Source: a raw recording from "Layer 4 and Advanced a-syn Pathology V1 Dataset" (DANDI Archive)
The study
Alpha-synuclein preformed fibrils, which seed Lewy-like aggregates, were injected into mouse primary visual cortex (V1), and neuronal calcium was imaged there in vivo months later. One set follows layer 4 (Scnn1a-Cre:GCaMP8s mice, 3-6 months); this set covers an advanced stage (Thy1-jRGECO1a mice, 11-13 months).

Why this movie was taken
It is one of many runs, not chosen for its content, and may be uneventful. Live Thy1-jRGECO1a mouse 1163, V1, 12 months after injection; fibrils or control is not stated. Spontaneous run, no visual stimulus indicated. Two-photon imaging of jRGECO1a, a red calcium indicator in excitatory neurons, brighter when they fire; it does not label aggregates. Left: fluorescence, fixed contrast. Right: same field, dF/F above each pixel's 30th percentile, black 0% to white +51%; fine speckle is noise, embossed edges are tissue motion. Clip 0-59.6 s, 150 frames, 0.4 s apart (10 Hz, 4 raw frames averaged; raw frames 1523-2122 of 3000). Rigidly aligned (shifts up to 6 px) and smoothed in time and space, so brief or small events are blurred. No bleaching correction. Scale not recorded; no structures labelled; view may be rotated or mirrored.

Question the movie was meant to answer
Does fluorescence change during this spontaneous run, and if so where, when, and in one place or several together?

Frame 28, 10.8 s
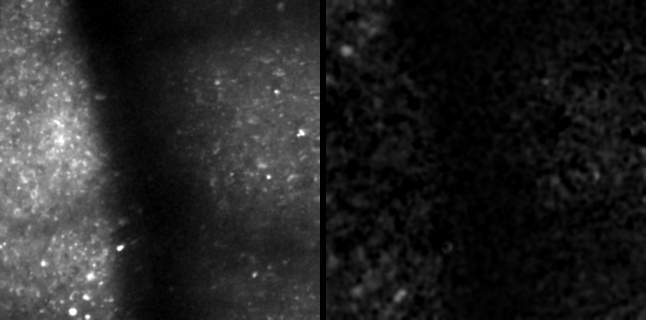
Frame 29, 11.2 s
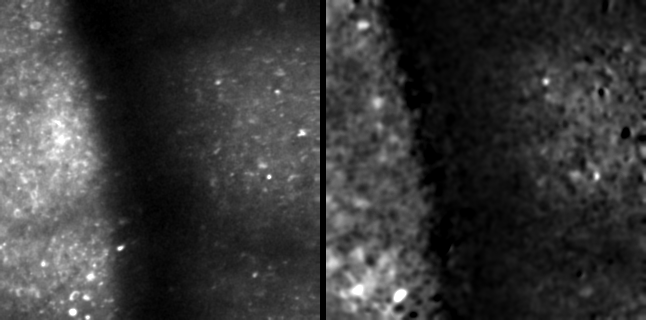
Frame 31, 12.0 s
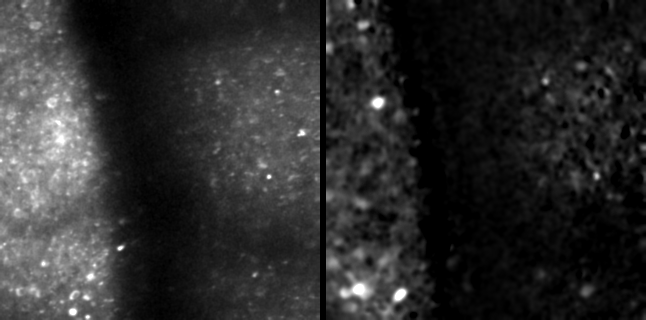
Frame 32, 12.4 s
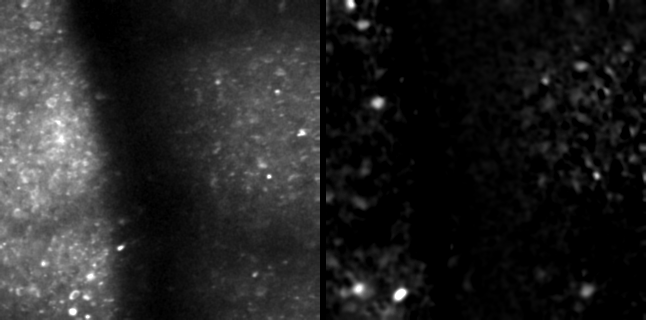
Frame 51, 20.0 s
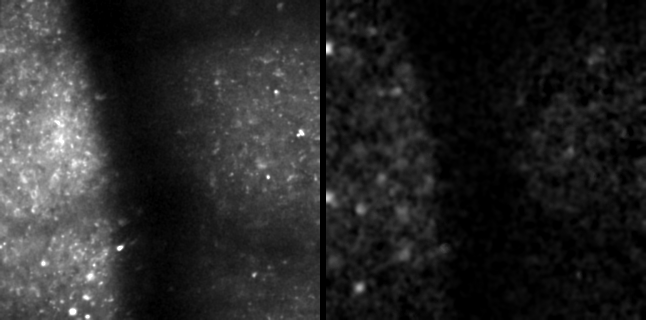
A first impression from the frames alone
Two groups of neurons may hold alternating epochs of many seconds, with one cell going quiet as the other group switches on. Seen: the compact site active at about 8.4-10.8 s appears to lie where the brighter soma of the later pair lies, a link the notes did not make. It is no longer distinct at 11.2 s, when the strongest bout recruits the ring group. It is not evident at 16.8-20.4 s, dominates quiet neuropil at 27-28.8 s, fires again at 34-37 s and 41.6 s, then is not evident in the sampled frames from 44 to 59.6 s. The cells among the bright bodies, the edge cell and the late-firing soma do roughly the opposite: active at 11-20 s and again from about 44 s or later, and mostly quiet at 27-39 s. Inference: the circuit may switch slowly between local assemblies, through arousal state or mutual inhibition, rather than each cell bursting independently. Defocus could hide the pair soma during movement, and a raised neuropil could mask it at 11.2 s, but the steady, quiet stretch at 16-20 s is harder to explain that way.

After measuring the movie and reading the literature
One neuron quiet while others fire
In one minute of mouse visual cortex, one neuron was active almost only when four chosen neighbours were silent, but this changed over just twice, followed movement in only two of four bouts, and is most likely ordinary variation with the animal's state or chance timing.

What cannot be tested comes first. The claim needs longer data with more handovers and a running or pupil record. Neither is available: the rest of this run was not supplied and the record holds no behaviour. Everything below rests on one minute and two handovers.

Seen: one neuron near the top left (A) is active mainly at 8-11, 26-30 and 32-43 s, with small rises in the first seconds and one blip at 52 s. The ring, its neighbour and the late cell switch on at about 11 s and again at about 43-45 s and are quiet while A is active at 27-40 s. A overlaps with any of the four comparison cells in 5 of its 37 on-frames where 18.5 are expected. The relation holds in both halves of the clip and without neuropil subtraction. A's early and late sites are one cell, and its silence is not lasting defocus, since its resting patch and surround look the same.

Not supported: two groups. A's partner B is not anticorrelated with the four cells, those four disagree among themselves, and neither side is on in 43 of 150 frames. Only 5 of 51 other ROIs, A included, are anticorrelated with the four, against about 2.5 by chance, although one correlates 0.59 with A. Allowing for choosing an extreme cell, p is 0.18.

Untested cause: my preferred reading is that movement or arousal raises some neurons and leaves others idle, as documented for fidgets in visual cortex, where 12% of cells stay active and 21% are depressed (PMC9512619). This is weaker than it looks. At the two bouts that open the group epochs A fell, but at the other two of four A rose. A's correlation with the motion proxy is weak, and removing the proxy leaves the anticorrelation in place. I therefore put it at about 45%, barely above independent bursting with selection at about 40%. Mutual inhibition is untested.

Processing: four-frame averaging, smoothing and rigid alignment cannot create opposite changes in cells at different places, but they lengthen events and could hide brief ones during movement. Excerpting is the larger risk: a one-minute window of a five-minute run can make slow independent bursts look alternating. The 30th-percentile baseline rescales dF/F and does not by itself cause alternation (inference).

Four other movies show other fields; three had excess anticorrelated pairs and one, same mouse, had none. The fibril study opened reports more whisking-linked correlation, not alternation. Injection status is unknown, so nothing here bears on pathology. What is new is a single-cell example over two cycles.

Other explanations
(1) Independent slow bursting, picked after the fact, about 40%. For: two handovers, selection-corrected p 0.18, B does not follow, 5 of 51 anticorrelated ROIs vs about 2.5 expected. Against: holds in both halves; 27 negative pairs vs 9.5 by shift.
(2) Mutual inhibition or intrinsic switching between assemblies, about 7%. For: little overlap, not removed by the motion proxy, possible A-like cells. Against: neither side on in 43 frames, the four cells disagree, no causal test possible here.
(3) Axial shift or defocus, about 5%. Against: unchanged texture, no flagged movement frame at 16-21 s. Brief loss during bouts not excluded.
(4) Neuropil masking or over-subtraction, about 3%. Against: present with no subtraction (-0.31), though weaker.

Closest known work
Nearest: PMC9512619 (passages opened). Same: mouse visual cortex two-photon; spontaneous fidgets split neurons into active 12%, phasic 13.9%, depressed 21.3%, neutral 52.8%. Differs: behaviour filmed, many animals, event-triggered. Left as new: only that one A cell and four others were nearly exclusive over two cycles of about 10-17 s, in a mouse of unknown injection status.
PMC5030095 (passages opened): V1 excitatory neurons vary in locomotion modulation, 47% responsive with stimulation, 28% in darkness; running measured, no alternation in passages read.
PMC8643497 (passages opened): striatal fibrils, S1 at 9 months; more spontaneous activity and more whisking-associated correlation, no difference in stationary epochs.
PMC8376248, PMC11015011 (not opened, abstracts): V1 ensembles stable over weeks; 'offsemble' neurons inactivated by visual stimuli.

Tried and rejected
Defocus as cause of A's lasting silence. Two different cells at 8.4 and 28 s. Simple bout-triggered suppression of A (2 of 4 bouts). Neuropil subtraction as sole cause. Edge padding gave only a coarse displacement flag. First trace script failed, rerun. Pair counts with movement frames replaced by masked ones.

